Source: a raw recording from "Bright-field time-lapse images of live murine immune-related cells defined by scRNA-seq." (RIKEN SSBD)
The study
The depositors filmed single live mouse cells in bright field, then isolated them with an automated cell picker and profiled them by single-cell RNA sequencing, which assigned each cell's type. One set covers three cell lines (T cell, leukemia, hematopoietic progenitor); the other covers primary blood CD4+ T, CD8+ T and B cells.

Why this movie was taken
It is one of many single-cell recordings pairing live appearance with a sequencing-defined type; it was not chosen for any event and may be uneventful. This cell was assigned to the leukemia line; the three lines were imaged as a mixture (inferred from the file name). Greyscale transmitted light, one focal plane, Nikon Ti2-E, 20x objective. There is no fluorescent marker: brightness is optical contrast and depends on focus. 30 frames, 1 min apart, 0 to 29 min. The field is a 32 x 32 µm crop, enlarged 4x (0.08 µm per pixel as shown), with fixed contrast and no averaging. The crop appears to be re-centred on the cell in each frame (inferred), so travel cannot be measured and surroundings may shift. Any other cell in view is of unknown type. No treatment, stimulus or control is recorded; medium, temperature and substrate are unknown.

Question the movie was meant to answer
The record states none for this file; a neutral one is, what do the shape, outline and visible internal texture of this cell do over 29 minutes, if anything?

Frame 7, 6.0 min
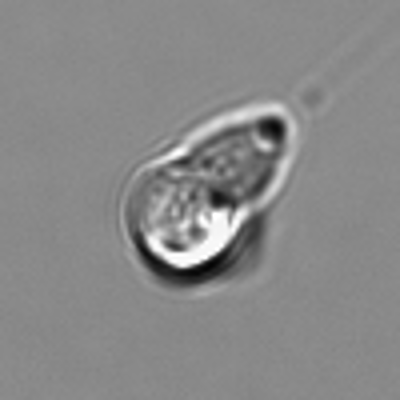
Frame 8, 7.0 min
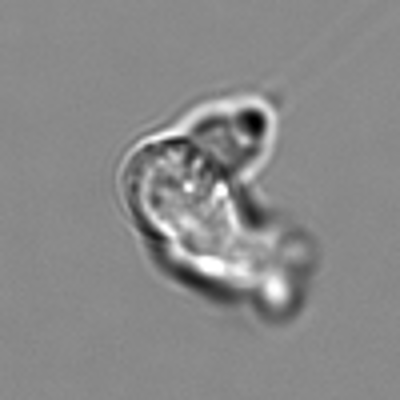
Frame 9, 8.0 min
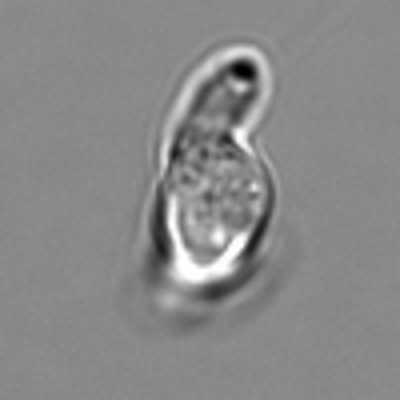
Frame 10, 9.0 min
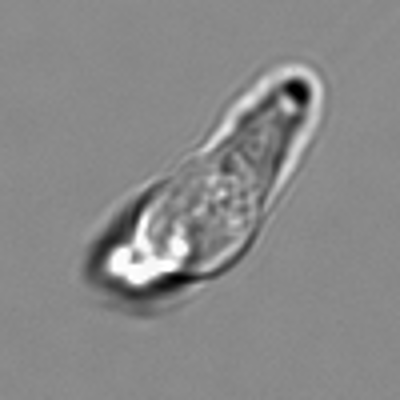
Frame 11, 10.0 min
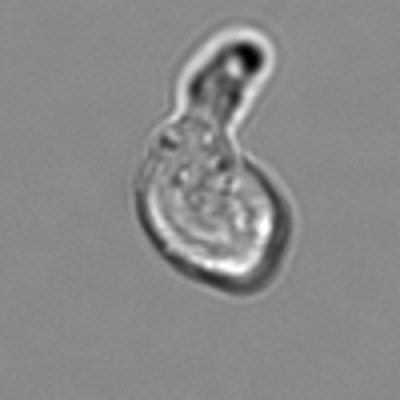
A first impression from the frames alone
Spots on the rear strand get closer to the cell in three separate episodes. Seen: each time a distinct spot appears on the faint strand, it is nearer the apex a minute later. By rough eye measurement this is about 3 to 1 µm at 6-7 min, about 6 to 2.5 µm and then next to the apex at 16-18 min, and about 2 to 1 µm at 23-24 min. The notes recorded single spots but not this repeated inward trend. Known: retraction fibres and tethers can carry membrane swellings. Inference: the cell may reel in strand membrane as beads, perhaps recovering surface for the next front. Alternatives are an inclined strand whose focus crossing slides inward as the rear changes height, or a rear moving back toward a fixed bead. With one frame per minute, spot identity between frames is assumed.

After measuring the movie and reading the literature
Beads on a trailing thread near one cell
In one crawling mouse leukemia cell, spots that look like beads on its trailing thread ended up against the cell's rear in three of three named episodes, and they travelled with or toward the cell rather than staying fixed on the dish; whether the cell takes their membrane back was not tested.

Missing tests first. A focus stack, second-scale frames, a membrane dye and the uncropped field are needed to prove a moving membrane bead, and none exists here. The only other opened cell with comparable rear strands (1 of 5 movies) shows no approaching bead. Everything below is one cell.

This cell crawls quickly with a narrow rear ending in a dark tip, from which a faint strand trails. Spots on that strand are real: they stand well above background and a bead-shaped filter finds them. Two (frames 18, 24) are round with closed rings and one (7) is nearly round; the others are elongated and may be thickenings or focus effects.

In 3 of 3 named episodes the spot gets nearer the rear: 4.1 to 2.6 um (frames 7-8), 4.5 or 7.0 through 3.9 to 2.3 um (17-19), and 6.1 to 3.3 um (22-25). The rule is not universal: frames 15-16 move outward, and two spots in frame 17 leave identity open.

The crop follows the cell, so a bead fixed to the dish could look as if it approached. Weak fixed background texture removes this crop motion: shifts from the upper half alone match in 29 of 29 pairs, from the other halves in 24-27 of 29, lag-2 sums close in 26 of 28, and unrelated movies give no comparable peak. The spots are displaced cellward in 5 of 5 named steps, by 0.9 to 5.3 um. In frames 23-25 the bead travels 8 um with the advancing cell; in 7-8 and 18-19 part of the closure is the rear relaxing backward. This assumes the texture and stage are stable references.

In two episodes the strand beyond the bead drops sharply in contrast as the bead appears; in the first the drop is small and not seen at every distance. Strand remains beyond the bead in the first two episodes, so the cell does not reel in everything. Spots beside the rear in frames 3, 5 and 30 have no recorded approach.

The best reading is tether material swelling, or a snapped tether recoiling, and being drawn or towed to the rear (about 60%). An inclined strand crossing focus remains possible (about 20%). Fusion and membrane recovery are untested.

The record mentions none of this. The nearest paper opened, on migrasomes, reports swellings on retraction fibres that form and shrink back; leukocyte tethers and tails also retract, while Dictyostelium trail vesicles stay put. What is left as new is only repeated cellward displacement of such spots behind one leukemia cell.

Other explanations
1. Focus crossing along an inclined uniform strand, about 20%. For: 5 of the spots are elongated and there is one focal plane; strand contrast varies up and down between frames, as changing height would do. Against: closed rings and near-circular shape in frames 18 and 24. No focus stack, so not excluded.

2. Bead fixed to the dish while the rear moves back, about 5%. For: the rear does move back in 7>8 (about half of the closure) and in 18>19. Against: spot displacement in 5 of 5 named steps, largest in 23>24>25 (3.1 and 5.1 um). This assumes the texture is a stable frame (camera or optics) and that the stage returns accurately; 7>8 (0.9 um) is the weakest.

3. Different spots in successive frames, or passing debris, about 15%. For: 1 min spacing, two spots in frame 17, one free particle in frame 20. Against: that particle has a bright centre and is off the strand; the order repeats three times.

4. Within the bead model, sliding on an intact tether versus recoil of a snapped one: a faint strand beyond the bead in episodes 1 and 2 suits sliding or one of several tethers snapping; in frame 24 no strand is detected beyond it at 4-5.2 um (2.1, at the null). Unresolved.

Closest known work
NEAREST: PMC9950420 (opened, passages): in NRK cells, swellings on retraction fibres form and some 'shrink back'. Same: transient swellings on trailing fibres. Differs: the passages read do not describe travel to the cell rear. Left as new here: only the repeated cellward displacement of such spots behind one fast leukemia cell.

PMC7617726 (opened, passages): review; unstable pre-migrasomes shrink back to the fibre, and a tension jump makes tubes pearl. No transport to the rear in the passages read.

PMC12887596 (opened, passages): amoeboid Dictyostelium leave vesicles at the end of trails that stay stationary while the cell moves on. Opposite fate.

PMC8230032 (opened, passages): neutrophil tethers; long ones retract given time, broken fragments recoil into spheres. Under flow; no bead travel in the passages read.

PMC13694715 (opened, passages): leukocyte lagging tails retract after active-Rho1 puncta; no optical bead in the passages read.

PMC13578904 (opened, passages): actin growth and retraction cycles in nanotubes pulled from axons; possible mechanism, other system.

PMC6334941 (not opened, abstract opening): theory of solid bodies moving in membrane tethers.

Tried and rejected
Gain-2.5 view saturated. The first matched filter was contaminated by cell interior; redone with a filled mask, where several main-movie hits are still at the cell front and the hits in other movies lie at cell edges or inside imperfect masks. Half-image registration fails for some pairs: left 17, 20, 25; right 10, 11; lower 2, 9, 16, 22, 24; lag-2 closure fails at 10 and 11. For 17>18 the left half differs by 2 native px (about 0.6 um), less than the 2.8 um displacement. The strand line fit works in frames 6-9 (sideways scatter +/-0.3 um) but fails in 5 and 10, and it tests only sideways motion. Between 16 and 17 the strand swings about 2 um sideways (by eye), so it pivots or that pair is less accurate. Optical mass was not integrated, because bright-field contrast depends on focus. The last search was refused, so 'not found' is weak.

Could processing have made it? The cell-following crop does create apparent motion, which is why it was removed by registration. It also hides the strand's far end and may cut off beads that stay behind, biasing towards beads near the cell. The single focal plane could mimic elongated patches. Bicubic 4x enlargement smooths a spot about 5 native px wide and adds no true resolution, but is unlikely to invent a ringed spot. No averaging or projection was used. The three episodes were picked after viewing.

